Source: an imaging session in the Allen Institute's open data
# Inhibitory cells in visual cortex follow the beat of an impatient mouse

This mouse was supposed to wait until a picture changed and then lick. For most of the hour she instead lunged and licked about every four and a half seconds, whether or not anything had changed. The inhibitory neurons of her primary visual cortex went with her. Nearly nine in ten brightened with the lunges, in a wave about four times the size of their response to a repeated picture.

Underneath this rhythm the same cells were excellent visual reporters. They marked a change of picture within a tenth of a second, even when the mouse was scored as missing it. Unexpectedly, half of them settled at their highest level during the same one of the eight pictures.

## The cells and the task

Cortical inhibition comes from several families of neurons. Other work has shown that parvalbumin (PV) cells mainly restrain the cell bodies of excitatory neurons, somatostatin cells their dendrites, and VIP cells other inhibitory neurons. Further types occupy layer 1, just under the surface. Here all the families carried the calcium indicator jGCaMP8s, so the recording samples local inhibition as a whole but cannot name any cell's type.

A two-photon microscope followed 720 of these cells in a six-month-old female. They lay in eight planes from 41 to 335 µm deep, under a patch 400 µm wide, and each was sampled 9.5 times a second. Activity is given as ΔF/F, the percentage rise in a cell's fluorescence above its baseline.

The mouse was still in training on the Allen Institute's change-detection task. A natural picture flashed for a quarter of a second every three quarters of a second, with grey in between. After a variable number of repeats another picture took over, and a lick within about 0.7 s earned water. Licking early postponed the change, which in practice required three seconds of restraint. The hour held 4,804 flashes and 162 changes. Leaving aside five free rewards at the start, she collected water on 80 of 157 changes (51%). Repeats after a similar wait drew an equally prompt lick 30% of the time.

## Each lunge sends a wave through the inhibitory population

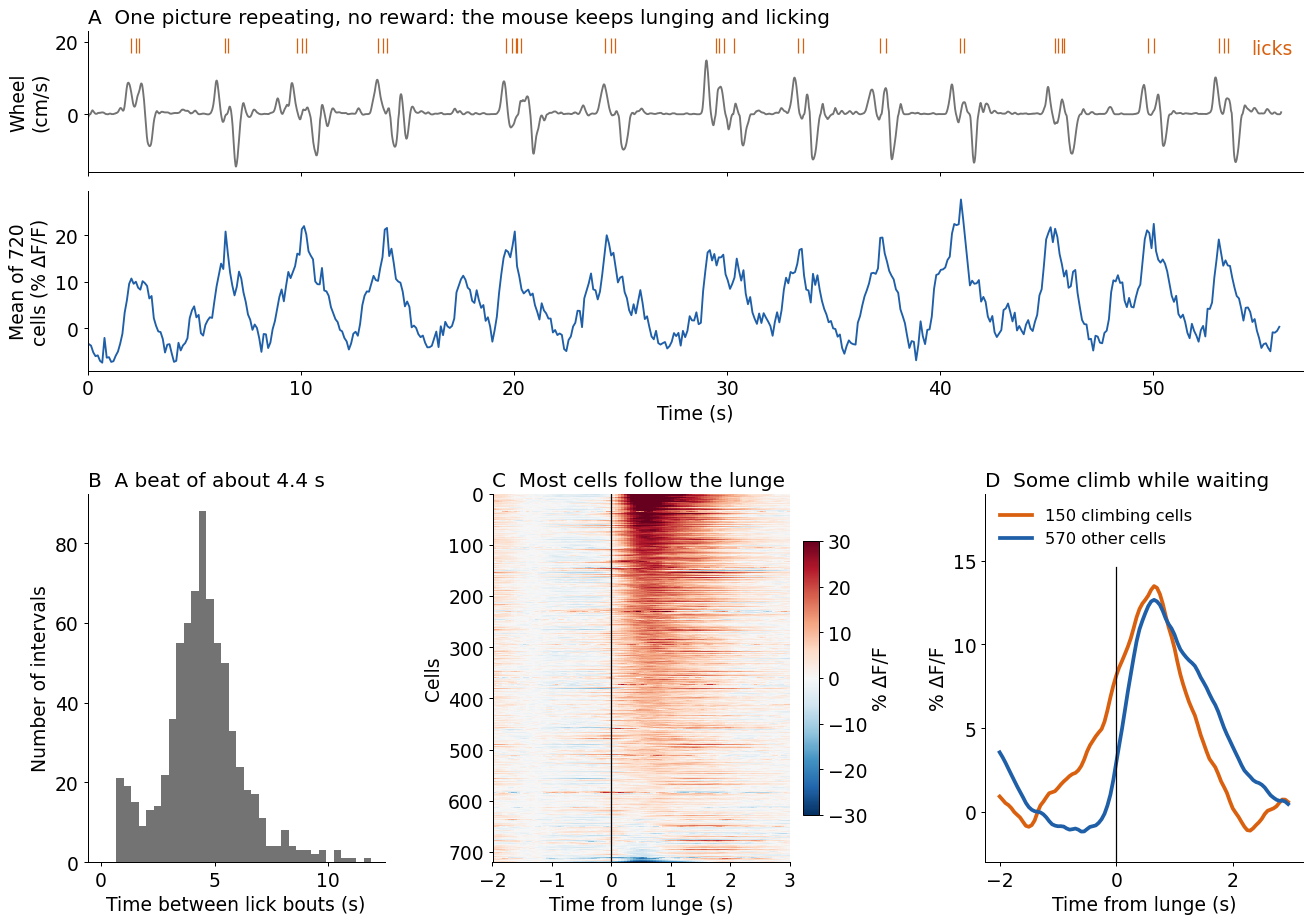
*A, a particularly regular minute. B, the spacing of lick bouts over the hour. C and D, activity around unrewarded lunges, with the average response to the pictures removed. Cells were ordered and grouped on one half of the lunges and are shown on the other.*

The mouse made 746 bouts of licking, a median of 4.4 s apart, and 89% brought no water. The typical bout began with a push that moved her running wheel about 3 cm forward. Three licks followed about half a second later, and then the wheel rolled back. "Lunge" is my name for this signature on the wheel. The flashes set its fine timing: 61% of lunges began 0.2 to 0.45 s after a picture appeared, nearly twice the chance share.

Across 298 unrewarded lunges that started from rest, 87% of the cells brightened more than they did at arbitrary times, and 5% dimmed. Wherever the lunge fell between flashes, the average cell rose by about 12% ΔF/F, against 3% for a repeated flash. The wave was already under way as the wheel began to turn. It peaked 0.7 s later and had almost gone by 2.5 s. It recruited 92% of cells in the two shallowest planes and 75% in the two deepest, and it was about as large in the second half hour as in the first.

A lunge also jolts the brain, which can imitate activity. A few excluded cells at the border of the image slipped partly from view with each push and so served as a gauge of the sideways jolt. The wave did not grow with it: it measured 12% on the steadiest quarter of lunges and 9.5% on the most disturbed. Nor was it just glow from the surrounding mesh of axons and dendrites: three quarters of cells still rose when that glow was subtracted in full. The few dimming cells could still reflect motion.

The cells were not simply following the tongue or the feet. Between one and two seconds after a reward, the mouse licked four or five times a second and turned the wheel at 7 cm/s, yet the population stood at only 12% ΔF/F, against 6% at rest. At a similar speed it reached 21% a second into a run, and 29% in sustained locomotion. Water added little at first. About a second into rewarded and empty bouts activity was nearly equal, although 15% of cells were more active in the rewarded ones and 11% less. A second later, as she kept drinking and moving, the population stood about 4% ΔF/F higher after rewards.

The probable source is a signal tied to starting an action and to the arousal that goes with it, carried by acetylcholine or by feedback from other cortical areas. That is a guess, and an eye movement with each lunge could contribute. Movement did not dominate at all times. Over the whole hour, behaviour alone accounted for 19% of the average cell's variance and the pictures for 11%. Outside running bouts the order reversed, to 8% and 13%.

## A fifth of the cells climb during the wait

While the wheel was still, 150 cells (21%) grew steadily brighter. They gained 4.5% ΔF/F in about the last second before a lunge, while the remaining cells lost 0.6%. Climbing cells occurred at every depth. They were comparatively indifferent to running, which raised them by 12% ΔF/F against 31% for the others.

This looks like a timer that launches the next attempt, but two results argue against it. First, the cells did not reach a fixed level at which the mouse moved. They had climbed 4.7% by the end of waits of about 2.8 s, 7.5% after 3.5 s and 10.4% after 4.6 s. Second, the population gave little or no extra warning of a lick. On a scale where 0.5 is chance and 1 is perfect, elapsed time and other outward circumstances predicted an imminent bout with a score of 0.70. Adding the cells left it near 0.7.

The climb therefore reflects time since the last action better than the decision to make the next. The simplest mechanism is recovery from a suppression that follows each lunge. Growing expectation of a change is also possible. The surrounding tissue brightened too, as it might if blood vessels narrowed again after a movement, but less than the climbing cells and equally around cells that did not climb.

## Most cells announce a change, rewarded or "missed"

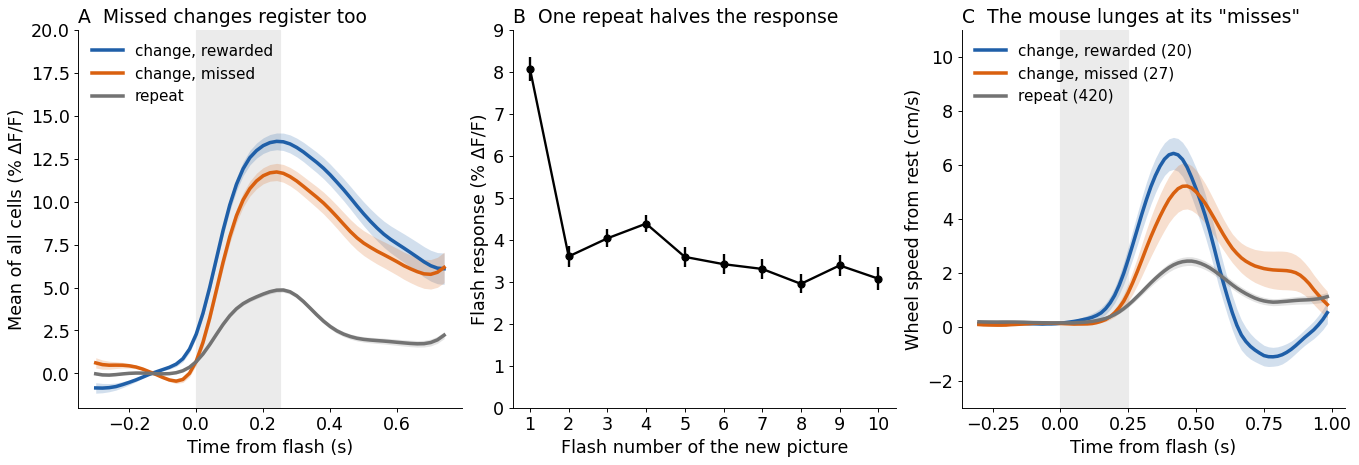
*Grey bands mark the flash. Repeats in A and C came after at least three seconds without licking, as changes did. C includes only flashes met at rest. Smoothing makes curves start slightly early. Shading and bars are standard errors across trials.*

The first flash of a new picture raised the population by 11.4% ΔF/F. Repeats of the same pictures, matched for licking and running, raised it by 4.3%. The change response was reliably the larger in 623 cells (87%, or two thirds with the surrounding glow subtracted in full) and the smaller in just one. The difference was clear by 80 ms, whereas the wheel typically began to move at 280 ms. It survived on the 14 changes during which the wheel stayed still, at 8.8% against 2.6%.

The burst reflected what each cell liked but did not require it. A change to a cell's favourite picture evoked 16% ΔF/F. A change to its least favoured evoked 7.6%, still more than the 5.7% evoked by a repeat of the favourite.

Adaptation was nearly complete after one presentation. Measured against the grey on either side, the response fell from 8.1% on the first flash to 3.6% on the second, and settled near 3%. In long series, flashes 21 to 30 were answered as well as flashes 5 to 10. The hour brought no steady decline either.

Depressing synapses would produce this pattern. A model built on them matched the responses of excitatory neurons and the errors of mice in this task better than one built on persistent activity (Hu and colleagues, 2021). On that account, a new picture arrives through rested synapses. PV cells connect with most nearby excitatory neurons and are broadly tuned while keeping individual preferences (Znamenskiy and colleagues, 2024), so they would feel the surge whichever picture it is.

Missed changes evoked nearly the full burst, 10.5% ΔF/F against 12.2% for rewarded ones. The population's pattern separated changes from repeats with a score of 0.96 whether or not the mouse licked in time. It would be natural to conclude that the cortex saw what the mouse did not, but the wheel complicates that story.

On 47 changes the mouse was at rest as the picture appeared. She lunged at 43 of them (91%), compared with 44% of repeats after a similar wait. Of the 27 that went unrewarded, 23 drew a lunge, and in 21 of these her tongue reached the spout 0.7 to 1.2 s after the change, just too late. So when she started from rest, most misses were slow responses to changes she had probably detected.

That does not cover all 77 misses. On 37 of them, mostly during running, no lick came within two seconds, and the burst was still 11% ΔF/F. Conversely, a fifth of her rewards came from licking that began within 0.2 s, too soon to be a reaction. Hits and misses therefore say little about what she perceived.

## One picture slowly lifts half the cells

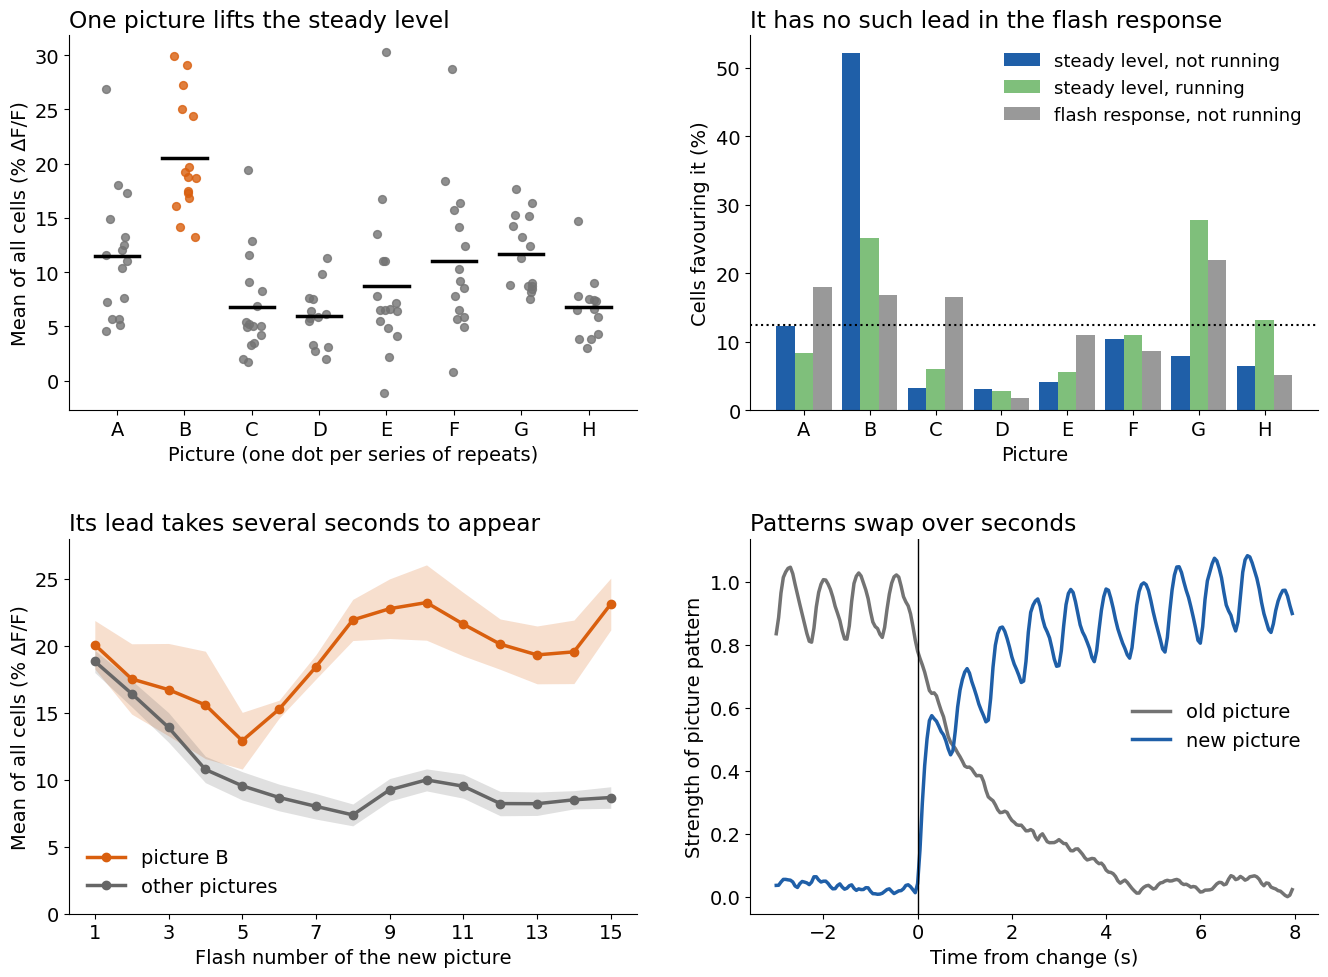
*The eight pictures are lettered A to H. Left, population activity outside running, by series of repeats (top) and flash by flash (bottom, with standard errors). Top right, the dotted line is an even split. Bottom right, how strongly the population expresses each picture's usual pattern around a change.*

Each picture set the cells to a characteristic level that lasted as long as it kept repeating. In 95% of cells this level depended reliably on the picture. Outside running, 52% of cells were most active during picture B (number 62 in the Institute's set), and no other picture claimed more than 13%. The population averaged 19% ΔF/F during B and 9% during the others.

Cells that fluctuate together can crown a winner by accident: with the pictures' labels shuffled the leader typically took a third of them, and occasionally half. B, however, won repeatedly. The weakest of its 15 series exceeded 82% of the 104 series of other pictures. It did not visibly excite the mouse, who made about 13 lick bouts a minute during B and 12 to 13 during the rest. Its share was 58% when she was wholly still.

The bias depended on depth and state. B was the favourite of nearly 60% of cells down to 256 µm, but of 32% in the two deepest planes. During running its share fell to about a quarter, level with picture G, though running supplied fewer flashes to judge by.

Yet B was an ordinary picture as each flash arrived. It gave the largest flash response in only 17% of cells (29% when she was wholly still), and its change burst was no larger than the others. Its lead over the other pictures was just 1% ΔF/F during the first two flashes and averaged 11% from the eighth onward, five seconds in.

An especially effective feature in B, pooled from excitatory neighbours, should have enlarged the flash response, above all in the most flash-driven quarter of cells. Instead only a third of these favoured B, against nearly 60% of the rest. My guess is a slow input that B recruits, such as feedback from other areas, or an unmeasured shift in pupil, gaze or arousal. The pictures were not available to inspect.

A picture's pattern persisted through the grey gaps at about 80% of its peak. After a change it faded with a time constant of 2 s, while the new pattern built over several flashes. This resembles a memory, but if calcium cleared that slowly, which was not measured, it would by itself bridge the gaps about as well. It is not evidence that the cells kept firing.

## Preferences hold for the hour

The cells' steady levels across the eight pictures were similar early and late in the session, with a median correlation of 0.77. Half the cells kept exactly the same favourite. With B set aside, the correlation was still 0.72, so the stability was not owed to one shared preference. Patterns from the first 20 minutes identified the picture on 99.6% of single flashes in the last 20, once a series had settled.

One result did suggest drift: B's share of the cells fell from 65% in earlier series to 38% in later ones. That fall disappeared in moments when the mouse was still and had not run for 20 s, where the shares were 53% and 54%, though only a few early series of B qualified. The apparent drift may therefore come from the animal's state, including the aftermath of running, acting on inputs that changed little.

## Running lifts some cells and amplifies the flash in others

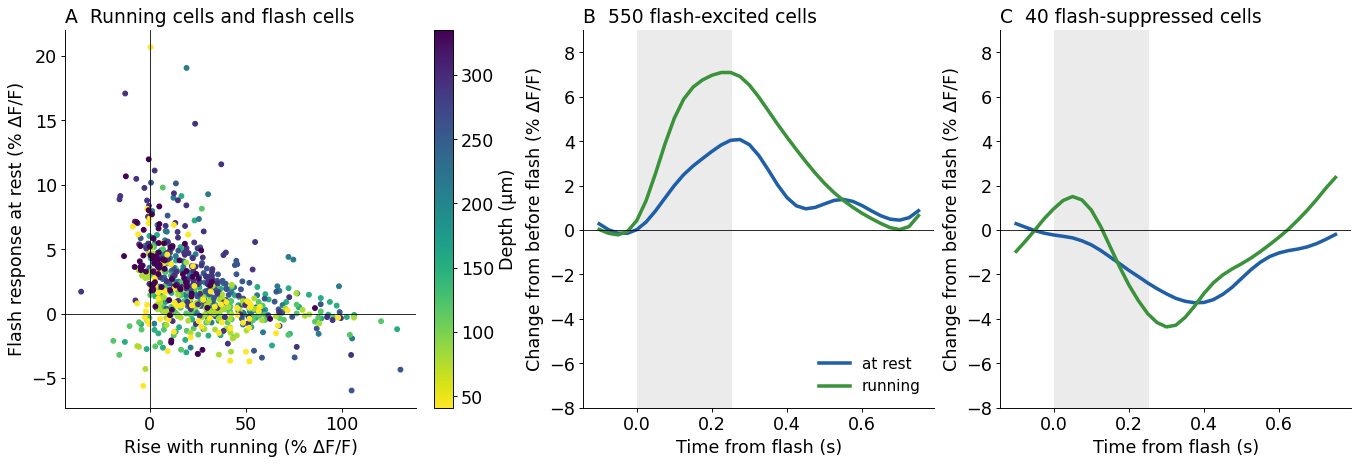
*A, each dot is one cell. B and C, average responses to repeated flashes, with the steady rise during running removed. Cells were classed on flashes other than those shown.*

The mouse ran during 15% of flashes, at a median of 17 cm/s. Running raised 86% of cells and lowered 5%. The median rise was 22% ΔF/F, but a tenth of cells gained less than 1% and a tenth more than 60%. Each cell kept its own sensitivity from one half hour to the next (correlation 0.87). Cells lowered by running were commonest in the two deepest planes, where they made up 13%, against 1% at middle depths and about 6% near the surface.

Sensitivity to sustained running was only a weak guide to a cell's lunge response (correlation 0.29). The first second of a run, however, recruited much the same cells as a lunge (0.8, or 0.6 for runs begun without a lick), and the running pattern took over after two to four seconds. Starting and sustaining movement thus seem to engage the cells differently.

The cells most lifted by running were the least driven by repeated flashes. The two properties had a rank correlation of −0.47, which was negative in all eight planes and remained −0.39 after allowing for depth and brightness. The quarter of cells least lifted by running answered a flash at rest with about 4% ΔF/F, and the most lifted quarter hardly at all. Flash responses also grew with depth, from about 1% in the two shallowest planes to about 4% in the two deepest.

In 550 flash-excited cells, running nearly doubled the response, from about 3% to 6%. In 40 flash-suppressed cells it deepened the dip from about 2% to 3%, roughly in proportion to their steady rise of 55%. These cells then climbed through the grey interval until the next picture knocked them down. Some of this amplification could come from the indicator, which does not respond linearly to firing. The identity of the picture survived it: patterns from outside running identified every settled flash during running.

Other work offers likely identities. Running raises VIP, somatostatin and PV activity alike during visual stimulation (Pakan and colleagues, 2016). VIP cells are suppressed by familiar pictures in this task and ramp up between them (Garrett and colleagues, 2020). Inhibitory subtypes also lie along a molecular axis, from PV basket cells that are most active in resting states to types favoured by arousal, with matching differences in acetylcholine receptors (Bugeon and colleagues, 2022). My guess is that the deeper, flash-driven cells are largely PV and somatostatin cells, and that the running-driven, flash-suppressed ones include VIP cells.

## What this session adds

In this patch of cortex, inhibitory activity combined a slowly established level set by the picture, a brief and widespread burst when the picture changed, and a large contribution from what the animal was doing. This learner had adopted a rhythm, and her inhibitory cells shared it. All of this comes from one mouse on one day, without a measure of the pupil or of excitatory cells. Whether the waves quieten the excitatory neurons, or release them by inhibiting other inhibitory cells, remains open. So does whether the rhythm fades as she learns to wait.

